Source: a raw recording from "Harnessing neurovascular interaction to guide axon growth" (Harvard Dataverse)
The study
The authors culture human brain endothelial cells (hCMEC/D3, unlabelled) with GFP-labelled human brain pericytes in collagen/hyaluronan hydrogels inside microfluidic devices, where they form microvessels. In the barrier assay, 4-kDa FITC-dextran is perfused through the gel, outside the vessels, with or without thrombin. No neurons or axons are described in this assay.

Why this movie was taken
It is one of several stage positions recorded in one device, collected to measure vessel permeability; fields may overlap and not every one need contain a lumen. The file name indicates a high-hyaluronan gel, static culture (read as grown without flow), and names no thrombin. Cells, dye and day 5 of culture are taken from the paper. Single panel, one confocal plane; grey is 488 nm fluorescence, showing GFP (bright cells) and dextran (diffuse) in the same channel. Regions with neither look dark. 39 frames, 92.7 s apart, 0 to 58.7 min; 0.82 µm/pixel. Time 0 is frame 1; perfusion onset and pump rate are unrecorded. Smoothed, shrunk, fixed contrast, gamma 0.7. Not registered, so gel or focus drift can move cells or take them out of the plane; abrupt view changes and horizontal seams are artefacts.

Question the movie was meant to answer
How is the dextran signal distributed in the gel and any vessel lumens over time?

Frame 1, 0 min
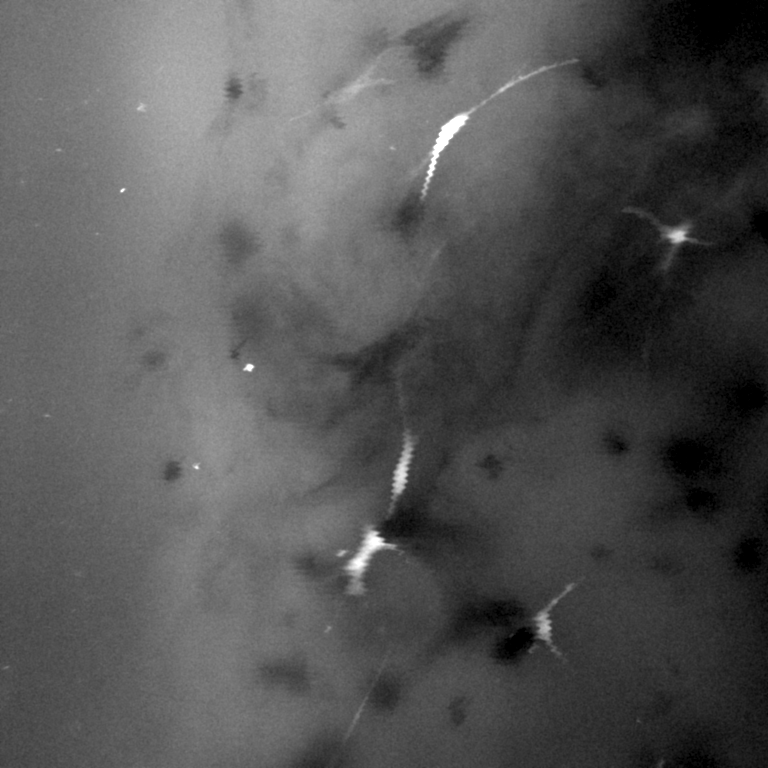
This is a model of the brain microvessel wall. Unlabelled human endothelial cells and GFP-expressing pericytes share a collagen/hyaluronan gel. In vivo, brain endothelial cells line the lumen and seal it with tight junctions, while pericytes lie against its outer face and help stabilise that barrier. Here the test runs from outside inward: 4-kDa FITC-dextran, small enough to diffuse through hydrated matrix, is supplied to the gel, and a sealed vessel should delay its entry into the lumen. Thrombin, which loosens endothelial junctions, is not named for this file.

The dextran has already entered much of the gel, so time 0 is not dye arrival. Its signal falls from a bright zone bordering a smooth, almost cell-free region, probably the supply channel or gel edge, toward the dark far side, which suggests that loading is incomplete, although depth and illumination could contribute. The pericytes are spread, some spindle-shaped with long processes and others stellate, as expected of cells gripping matrix. Dark patches about 15–50 µm across hold less dextran; that is the size of single unlabelled endothelial cells or small clusters, though small lumens cut across would look alike. One abuts a branched pericyte, compatible with pericyte–endothelial contact, but no continuous walled lumen can be identified yet.

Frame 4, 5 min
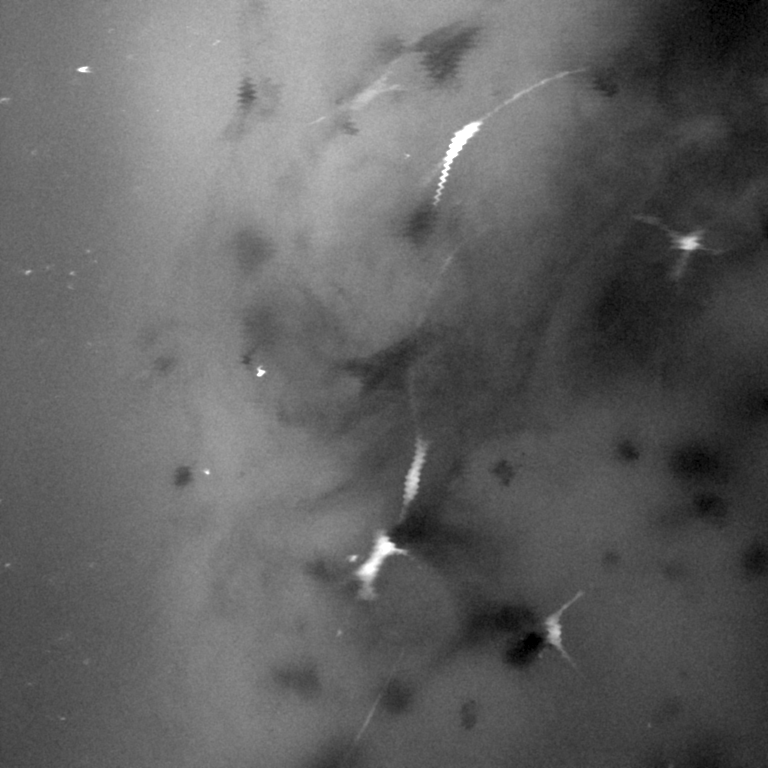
Dextran is still spreading into the matrix farthest from the cell-free zone. The broad dark area beside the stellate pericyte has lightened a little at each time point and its margin has softened, while the gel nearer the source has changed much less. Diffusion probably explains this: a 4-kDa FITC-dextran moves at about 130 µm²/s in plain collagen gel (PMC3842966), so it should cross a few hundred micrometres in minutes to tens of minutes. Slight refocusing could add to it. That area is therefore more likely slowly loading matrix, or out-of-focus shadow, than a sealed lumen. The compact dark patches remain distinct, as expected if cell membranes exclude the dye, but the darkest on the far side lighten along with the gel, and they do not show a junctional barrier.

Specks in the cell-free zone turn up in new places each time, whereas those among the cells keep their positions relative to them. This supports free fluid in a channel beside solid gel. The pericytes keep their arrangement and shift together by about 11 µm, so the gel or stage drifted and the cells did not migrate; their faintest processes fade probably through focus change.

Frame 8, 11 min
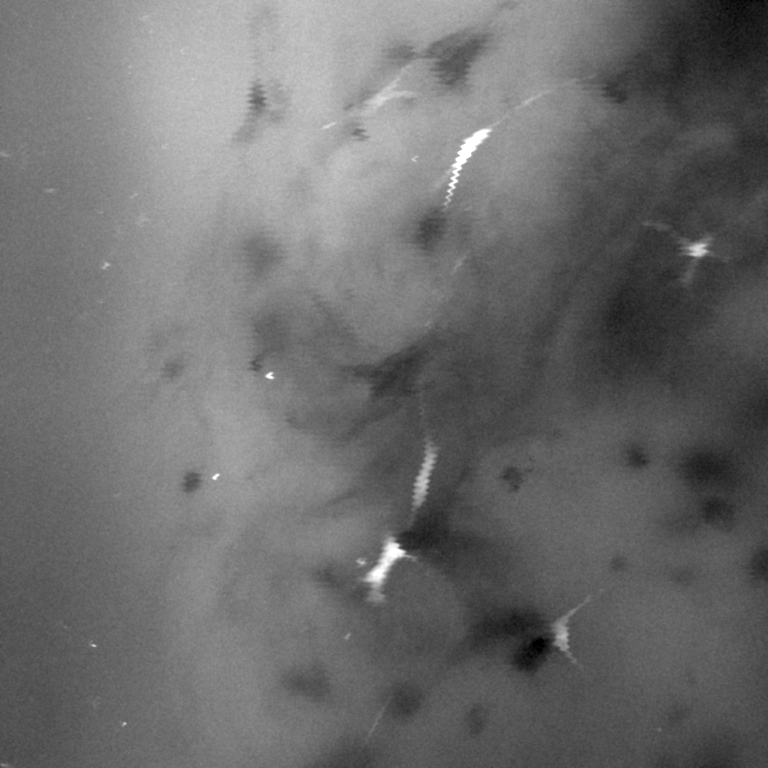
Dextran is still loading the matrix. The far gel gains almost as much signal in these six minutes as in the first five, and the cell-free strip and the gel beside it now brighten clearly too, so the supply itself is probably still rising. The far matrix nevertheless holds less dye than the gel near the channel. Pericyte GFP does not brighten in parallel, and the stellate pericyte's processes have dimmed, so a change in detection is an unlikely cause of so broad a rise.

The compact dark patches stay distinct. At about 130 µm²/s (4-kDa FITC-dextran in collagen gel, PMC3842966), open matrix of that size should equilibrate in seconds. Lasting darkness therefore supports exclusion by membranes, most simply the bodies of unlabelled endothelial cells. The far-side patches lighten along with the gel, which probably reflects glow from above and below, though slow dye entry would look similar.

The branched pericyte offers a candidate vessel contact: a faint arc continues from its process around a rounded area about 80 µm wide, as a pericyte would wrap an endothelial tube. The interior is about as grey as nearby gel and brightens with it, so if it is a lumen, dye entered before or early in recording; it could equally be gel. The cells moved together by another 7–10 µm without changing shape, which again indicates drift, not migration.

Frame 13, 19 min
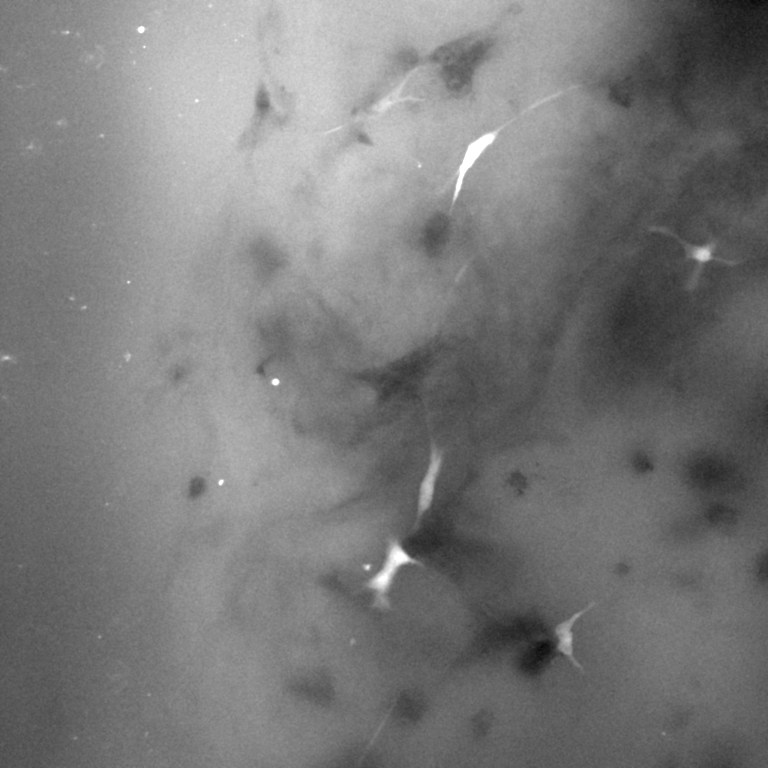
Dextran loading continues across the gel. The far matrix gains at least as much signal in these eight minutes as in the previous six, the gel among the pericytes rises with it, and the strip and adjoining gel also brighten. The lower far gel has caught up with the gel among the pericytes but still holds less dye than gel beside the channel; the upper far side lags further behind. Spread into the far side explains this better than a detection change, since pericyte GFP does not brighten alongside.

The sharper view, free of line jitter, shows the stellate pericyte's slender processes clearly again, so their earlier dimming was not retraction. Several dye-excluding patches now prove angular or spindle-shaped, with tapering ends, and one large one lies along a pericyte process. This strengthens their reading as spread, unlabelled endothelial cells, though a GFP-negative pericyte would look the same. Other patches remain blurred and probably lie off-plane.

The rounded area beside the branched pericyte brightens in step with nearby gel, and its arc is no clearer. It therefore offers no evidence of a dye-retarding wall. The pericytes kept their shapes with no sign of migration.

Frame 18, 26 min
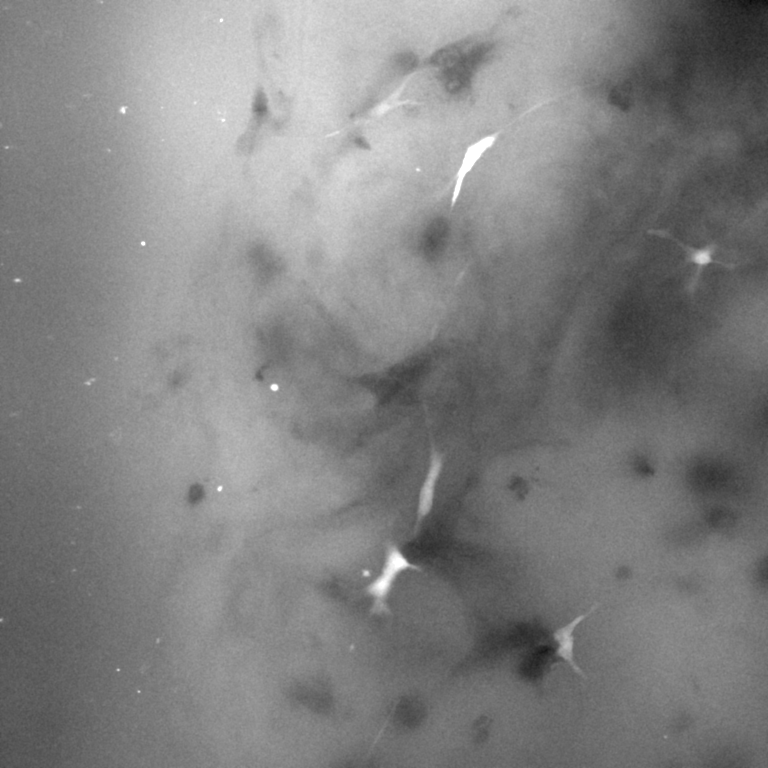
Dextran is still accumulating away from the channel while the channel side levels off. The strip and the gel beside its upper part gain little now, but the lower far gel keeps brightening steadily and has come up to about the level of the strip. That order, near side first and far side later, fits dye spreading through the matrix from the strip side. The gel at the border remains brighter still, and the upper far corner remains dark, perhaps through depth, illumination or off-plane cells.

The arc from the branched pericyte is slightly easier to trace, but the area it encloses rises with the open gel around it. If this is a lumen, it filled along with the matrix; delayed entry across an endothelial barrier has not been shown.

The pericytes keep their shapes while the field shifts by a few micrometres, so drift still explains the motion. The upper spindle cell's distal process fades, while the fine GFP strand between the upper and lower cells, already faintly present, gains a short visible segment just above the angular unlabelled cell, probably as slender processes leave and enter the plane. Neither shows retraction or growth. The angular patches still hold less dye than the gel, consistent with intact unlabelled cells.

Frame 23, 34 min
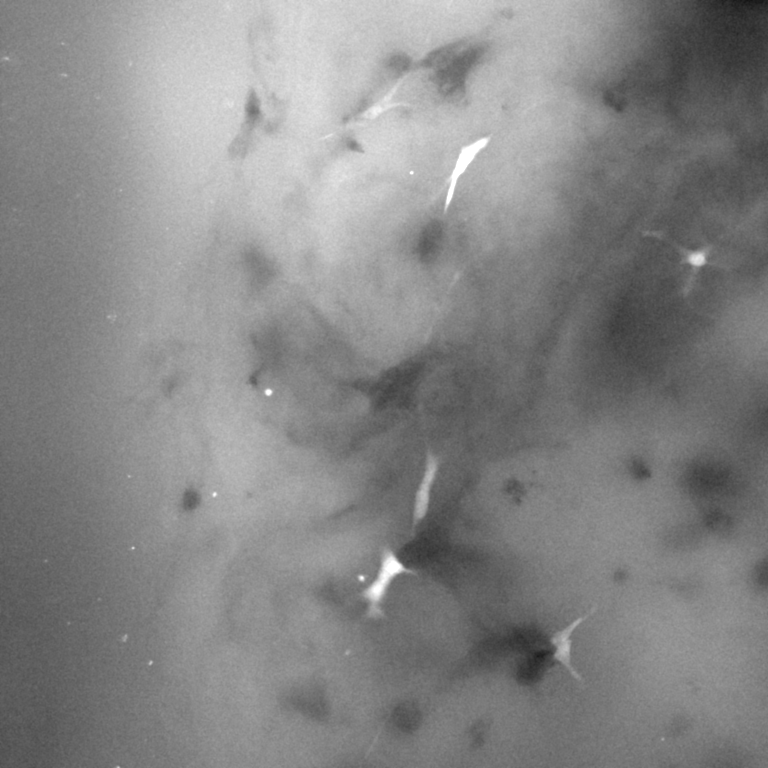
Dextran is still filling the far gel, though more slowly. The lower far matrix and the gel among the pericytes brighten again, while the strip and the gel beside its upper part hold steady. The area beneath the branched pericyte's arc rises with nearby gel, so it shows no delayed filling and no test of an endothelial barrier.

The upper spindle pericyte's distal process fades steadily to a trace, as does a fine process below the arc; the lower spindle cell's thin upper strand and the stellate cell's side processes also dim. Their cell bodies keep their shapes and the field shifts by about 4–6 µm, mainly back toward the channel, so slow focal drift explains this better than several cells retracting at once. The unlabelled cells still hold less dye than the gel, consistent with intact membranes.

The cell-free strip, where specks still come and go, is dimmer than the adjoining gel. A dye-supplying channel should be at least as bright under even illumination, so brightness here cannot be read directly as concentration: uneven illumination, optical depth or dye held by the matrix could lift the gel's signal. The later rise of the far side still suggests spread from the strip side.

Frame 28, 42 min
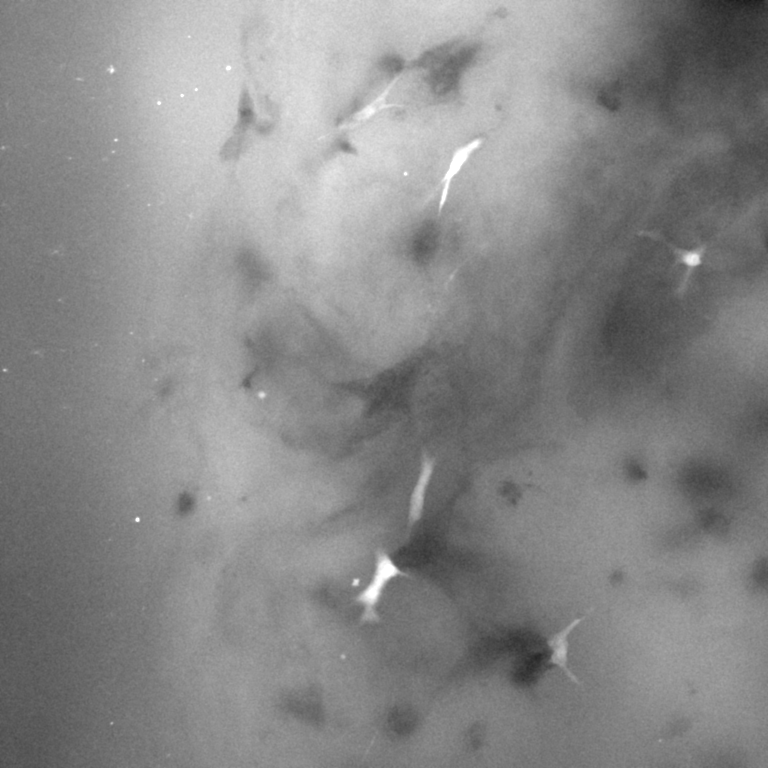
Dextran loading is slowing but has not stopped. The far gel and the gel among the pericytes still brighten a little, while the strip and the gel beside its upper part no longer do. The lower far gel is now brighter than the strip; the upper far side stays dimmer. The area beneath the branched pericyte's arc still rises with its surroundings. With no inside–outside difference that closes over time, the arc still gives no measure of endothelial permeability.

The pericyte bodies and unlabelled dye-excluding cells keep their shapes, consistent with intact membranes and little spreading or contraction. The pericytes creep toward the channel by about 3–6 µm, least at the one lowest on the far side. That uneven motion fits slight rotation or deformation of the gel better than cells crawling independently. The lower spindle pericyte's upper strand becomes clearer at 36–37 min and then fades again, so focus, not retraction, is the likely cause.

Specks keep passing through the cell-free strip, some smeared as if moving during the scan. They support mobile fluid there, but do not reveal flow rate or dye supply.

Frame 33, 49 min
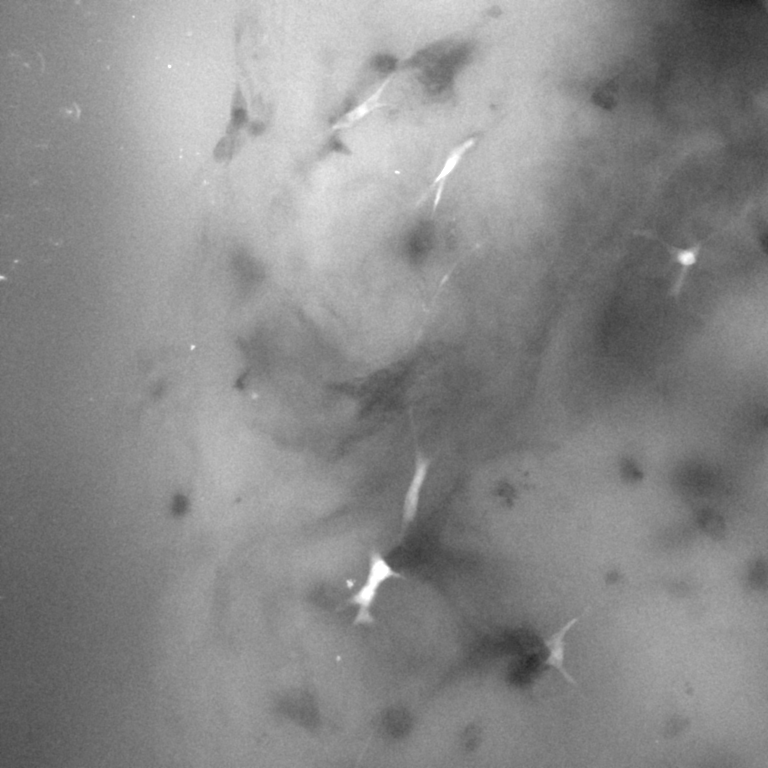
The lower spindle pericyte probably has a much longer process than its body suggests. Its thin upper strand sharpens again from about 46 min and by 49 min can be followed to the angular unlabelled cell above, as it could at the start. The fine GFP strand beyond that cell lies roughly in line with it, so the two may be parts of one process more than 150 µm long, with the middle out of plane or hidden; separate cells remain possible. In brain capillaries, thin-strand pericytes cover about 250 µm of vessel on average (PMC7775489), so the length is plausible, but no tube is visible here.

Focal drift, not rapid outgrowth, best explains these details, since the upper spindle pericyte dims while its second fine branch comes into view and the branched pericyte above it brightens. In living brain, such process tips extend or retract by up to 20 µm only over days to weeks (PMC7775489). The cells move about 3–6 µm toward the channel, again least at the lowest pericyte.

Dextran rises slightly further in the far gel and nears its plateau by the end. The unlabelled cells still hold less of it, and the area under the arc shows no selective filling, leaving endothelial permeability untested.

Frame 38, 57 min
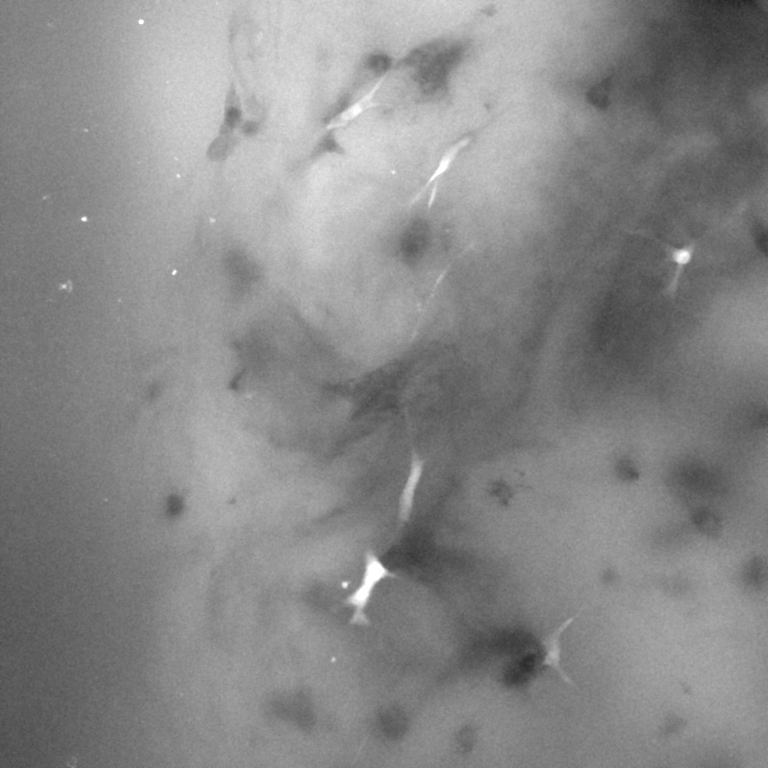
The pericyte–endothelial culture remains structurally stable, and dextran has now reached a plateau: neither the far gel nor the gel among the pericytes gains further, and the gel beside the strip dims slightly. The unlabelled cells stay darker than the gel, so their membranes still appear to exclude the dye. The area under the branched pericyte's arc neither fills nor empties relative to nearby gel. After almost an hour, this field supplies no inside–outside difference from which to judge endothelial permeability; low permeability and early filling of a lumen are equally unproven.

The fine GFP strand above the angular unlabelled cell becomes more continuous, while the lower spindle pericyte's process still reaches that cell from below. This modestly strengthens the idea of one process, perhaps 200 µm long, but the stretch across the dark cell remains unseen. Gradual refocusing explains its appearance better than growth, since the upper spindle pericyte thins and dims as its body leaves the plane while the other bodies keep their shapes.

The pericytes move about 3–5 µm toward the channel, still least at the lowest one. Slight rotation or deformation of the gel, on top of drift, therefore continues to fit better than a purely rigid shift.

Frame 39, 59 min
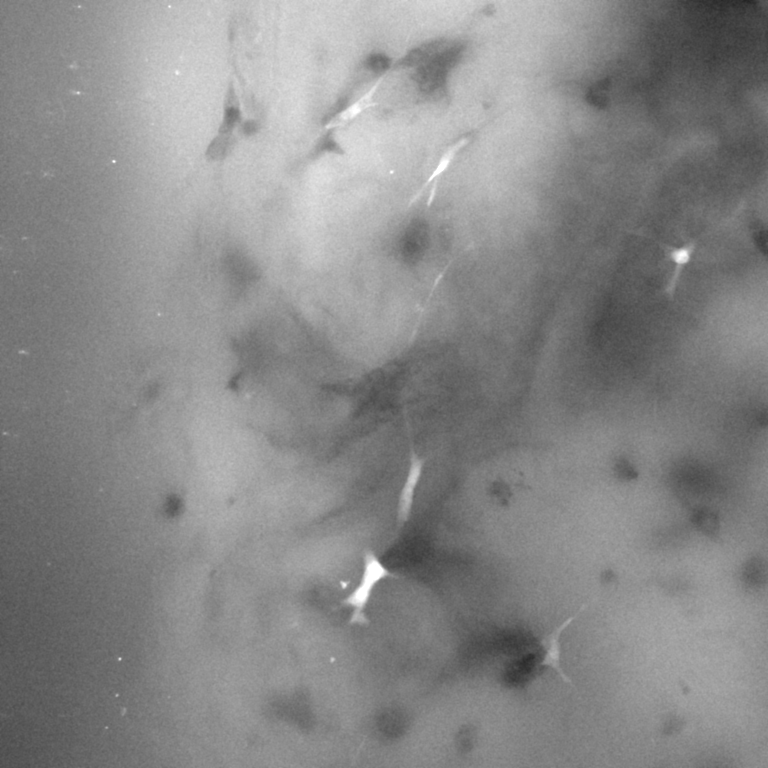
The dextran field and the cells did not visibly change over this last 93 s, so the plateau holds to the end. The unlabelled cells still exclude dye, and the area under the branched pericyte's arc still matches the nearby gel. Exclusion by cells is therefore supported, but the endothelial barrier remains untested here.

The pericytes keep their shapes and shift together by only about 1 µm or less, as in drift. The lowest pericyte's upper process can be traced roughly 10 µm further than at 57 min, but the same stretch was already visible at 56 min, so refocusing explains this and growth does not.

The specks in the cell-free strip have been replaced again, several smeared as if moving during the scan, while those beside the pericytes stay put. Two also vanish from the brighter border, so mobile fluid probably overlaps that zone, and the brightness step need not mark the gel edge.

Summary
This model of the brain microvessel wall combines unlabelled endothelial cells with GFP-pericytes in collagen/hyaluronan. FITC-dextran spreads through the matrix, and a sealed endothelium should delay its entry into a lumen.

By 0 min dextran already pervades much of the gel, but loading continues for most of the hour. The cell-free strip and the gel at its upper edge nearly level off by about 15–20 min, whereas the far gel keeps rising, ever more slowly, until about 49 min and is then steady to 59 min. Three other fields of the same device start darker and are still brightening at 59 min, and pericyte GFP does not brighten in parallel, so dye loading explains the rise better than focus or detection. The pace is what diffusion predicts: at about 130 µm²/s in collagen gel (PMC3842966), a 4-kDa dextran needs tens of minutes to cross several hundred micrometres. A supply that was still rising early on probably added to it.

Compact dark patches persist, consistent with unlabelled cells excluding dye. Sharp-edged patches near the strip stay at about half the local gel signal, but blurred far-side ones lighten with the gel, through out-of-focus glow or some dye entry. Pericytes show no clear migration, and their processes come and go mainly with focus. The field drifts about 20 µm away from the strip until about 26 min and then back, with a slight rotation and stretch that separates cells by a few micrometres.

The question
Partly answered. At 0 min the gel's dextran signal is highest beside the cell-free strip and falls toward the far side. The gradient then flattens: in the lower half, the far gel ends about as bright as the gel beside the strip, while the upper far corner stays at about a third of the upper border. That remaining contrast, and the dimness of the compact patches, may reflect depth, illumination or off-plane cells as well as dye.

Lumen filling is not answered. No continuous walled lumen is identifiable, and the rounded area beneath the branched pericyte's arc rises in step with nearby gel throughout. Early filling, a leaky wall or no vessel would all look alike, so permeability cannot be calculated here, and no thrombin comparison is possible.

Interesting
1. One pericyte may reach across an unlabelled cell. Aligned GFP strands, visible at the start and clearest at 49–59 min, run up to the angular patch from both sides, perhaps one process about 200 µm long; thin-strand brain pericytes cover about 250 µm of capillary on average (PMC7775489). It could bridge or hold endothelial cells. Confidence is low to moderate; a z-stack with membrane and CD31 labels would test it.

2. The upper branched pericyte lies along several unlabelled patches, clearest at 49–59 min. They might be an early endothelial cord with pericyte contact. Confidence is moderate for closeness, low for a cord; stain for CD31, VE-cadherin and collagen IV in 3D.

3. The gel beside the cell-free strip is brighter than the strip and gains more signal. Other fields of the device show no consistent dim edge on that side, so fixed uneven illumination is less likely; dextran might be retained by matrix, or optical depth may differ between fluid and gel. Confidence is low. Flat-field calibration, cell-free gels of different hyaluronan content and a washout would separate these, and a viability dye would show whether the lightening dark cells admit dextran or only collect out-of-focus light.

